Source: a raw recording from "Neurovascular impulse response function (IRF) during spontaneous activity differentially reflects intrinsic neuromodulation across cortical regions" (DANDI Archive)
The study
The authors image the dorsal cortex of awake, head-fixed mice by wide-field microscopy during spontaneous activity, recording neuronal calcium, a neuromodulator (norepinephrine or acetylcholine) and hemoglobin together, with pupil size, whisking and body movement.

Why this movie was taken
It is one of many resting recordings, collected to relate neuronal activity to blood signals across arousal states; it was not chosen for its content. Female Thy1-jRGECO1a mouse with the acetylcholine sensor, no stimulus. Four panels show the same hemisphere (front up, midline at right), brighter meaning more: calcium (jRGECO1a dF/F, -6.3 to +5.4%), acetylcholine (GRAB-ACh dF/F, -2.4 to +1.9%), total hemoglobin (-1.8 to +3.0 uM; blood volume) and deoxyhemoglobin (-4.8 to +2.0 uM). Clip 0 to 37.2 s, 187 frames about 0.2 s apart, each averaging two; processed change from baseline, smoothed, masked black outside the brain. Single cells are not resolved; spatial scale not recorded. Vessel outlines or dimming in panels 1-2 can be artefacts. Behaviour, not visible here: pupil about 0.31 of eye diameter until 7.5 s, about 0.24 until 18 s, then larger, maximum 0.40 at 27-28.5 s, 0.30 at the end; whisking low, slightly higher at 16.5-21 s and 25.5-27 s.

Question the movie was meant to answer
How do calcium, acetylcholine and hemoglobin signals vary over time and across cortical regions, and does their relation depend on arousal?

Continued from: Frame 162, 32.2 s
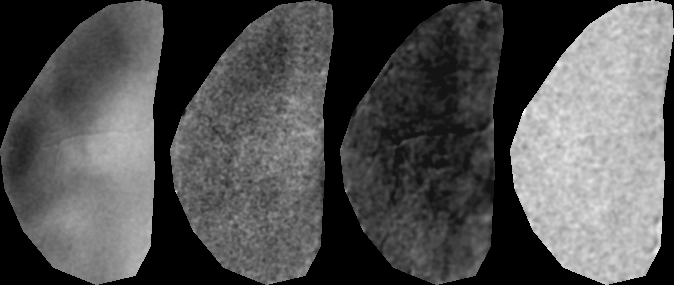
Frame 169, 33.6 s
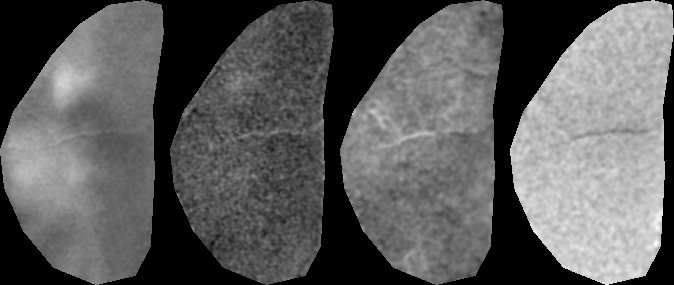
Blood inflow resumes across the hemisphere, ending the second volume loss. Blood volume is lowest at 32.2-32.4 s, rises from 32.6-32.8 s and by 33.4-33.6 s fills the oblique lateral vessel and lateral transverse vessel. The recent centromedial firing and the lateral burst could both contribute, but the rise also covers frontal cortex that was silent at 32.2 s, so a shared vascular influence is likely. Deoxyhemoglobin peaks near 32.6-33.0 s, then falls broadly. The transverse vessel turns from above to below its surroundings by 33.6 s, consistent with delayed washout.

Excitatory neurons keep cycling: lateral cortex rebounds from silence into a strong burst at 32.6 s, which moves to the margin at 32.8 s and gives way to a broad frontal-to-central trough at 33.0 s. By 33.4 s an intense anterolateral focus faces a silent lateral margin, which recovers at 33.6 s.

Acetylcholine falls hemisphere-wide to a low at 33.2-33.6 s. At 33.2 s deoxyhemoglobin is still near its peak, so absorption may explain the onset, but the low persists at 33.6 s as deoxyhemoglobin falls. Waning cholinergic drive is plausible, with rising blood volume possibly contributing. Its anterolateral brightening at 33.4 s copies calcium.

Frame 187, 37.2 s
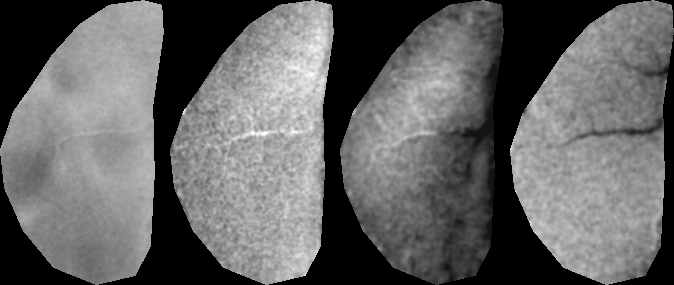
The cortex ends the clip with neurons evening out, acetylcholine rising and blood volume splitting by region. Excitatory neurons first intensify their cycling. Lateral-margin bursts recur at 34.4, 34.8, 35.4 and 36.4 s with pauses between them, the 35.4 s burst joined by a frontomedial band. Central cortex is active behind or beside them at 36.0, 36.6 and 37.0 s, and at 36.2 s the margin is deeply silent. By 37.2 s calcium is nearly even except for a lateral trough.

Central and anterolateral vessels fill by 36.4-37.2 s, about a second after the frontomedial and central firing, fitting arteriolar dilation. Posteromedial volume falls from 34.8 s, where calcium stays lowest throughout (about -1.7%), so the regional split again follows neuronal activity. Deoxyhemoglobin falls by 34.2 s, recovers, then dips in the veins again at the last frame.

Acetylcholine rises by 34.2-34.6 s and jumps in the final frame, strongest medially. Deoxyhemoglobin was similarly low at 34.8 s, so its absorption alone cannot explain this. A basal forebrain pulse is plausible, though the pupil is only intermediate, medial calcium also rises, volume along the midline drops abruptly in the same frame, perhaps through movement, and a single frame cannot show whether the rise lasts.

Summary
Excitatory neurons in dorsal cortex fire in shifting regional episodes, and the regional part of blood volume follows the regional part of calcium after about one second. Calcium flips within a few tenths of a second with no fixed rhythm, often in sequences that look like waves along or away from the lateral margin. Central vessels fill at 8.6-8.8 s after a burst at 7.8 s, posteromedial vessels at 13.2-13.4 s after 12.6 s, and anterolateral vessels at 14.2-14.8 s after a focus there. On top of this, blood volume and deoxyhemoglobin swing across the whole hemisphere about every 4 s, deoxyhemoglobin bottoming within about a second of a volume peak. At 17.2-18.8 s and 26.2-27.4 s bursting gives way to steady, widespread activity with high acetylcholine, as the pupil begins to dilate and just before its maximum. Burst-and-pause cycling returns by 19.0 and 27.8 s. Blood volume is highest while the pupil is small (13.8-14.2 s), drops widely at 28.2 s despite preceding activity, rebounds by 30.4 s, and drops again by 32.2 s. At 37.2 s calcium is fairly even, acetylcholine jumps medially in the last frame, and volume is low posteromedially.

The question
Partly. Calcium varies fastest and most regionally; blood volume is slower, and about nine tenths of the deoxyhemoglobin variation is shared by the hemisphere. Acetylcholine is mostly shared too, and its regional pattern copies calcium. Regional calcium predicts regional blood volume at about 1 s whether the pupil is small (correlation 0.46) or larger (0.43), weakest around the pupil maximum at 26-30 s (0.24). Hemisphere-wide calcium does not predict hemisphere-wide volume. That shared part instead tracks arousal here: volume averages +0.8 uM while the pupil is small (7.5-18 s) and -0.2 uM afterwards, with the same mean calcium. In other mouse work too, blood signals split into a local neuronal and a global pupil-related part (PMC4922613). With one main arousal cycle, possible movement, and a positive volume-pupil relation in two other recordings compared (one from this mouse), the direction of the arousal effect is not established.

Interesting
1. Bursts and deep regional pauses occupy most of the recording, even near the pupil maximum (27.8 s), yet twice give way to more than a second of steady activity with high acetylcholine (17.2-18.8, 26.2-27.4 s). These could be brief cholinergic micro-arousals. The pattern is clear; the cause is a guess, and silence is inferred from calcium. Test with multisite electrophysiology and silencing of basal forebrain cholinergic neurons.

2. Acetylcholine repeatedly rises most medially (4.8, 18.2, 26.4, 29.8 s), usually where calcium is raised too, and its mean level falls as deoxyhemoglobin rises. A comparable system reports 3-9% jRGECO1a light in the green channel (PMC11177117). The regional pattern may therefore be crosstalk or locally coupled release; the start at 17.0 s and the frontomedial rise at 29.8-30.0 s, while calcium there was low, are better candidates for release. Confidence is low. Test with a ligand-insensitive sensor and calcium imaging of cholinergic axons.

3. Deoxyhemoglobin swings by several uM across the hemisphere about every 4 s, without a matching calcium rhythm. It could be vasomotion, reported at 0.05-0.25 Hz in awake mice (PMC12361817), breathing or pressure changes. The swing is clear, its cause unknown. Test with arteriole diameter, respiration and blood-pressure recording. By contrast, the low posteromedial volume at 25.6 and 37.2 s lies where calcium was lowest over the preceding seconds, so local coupling may explain it.

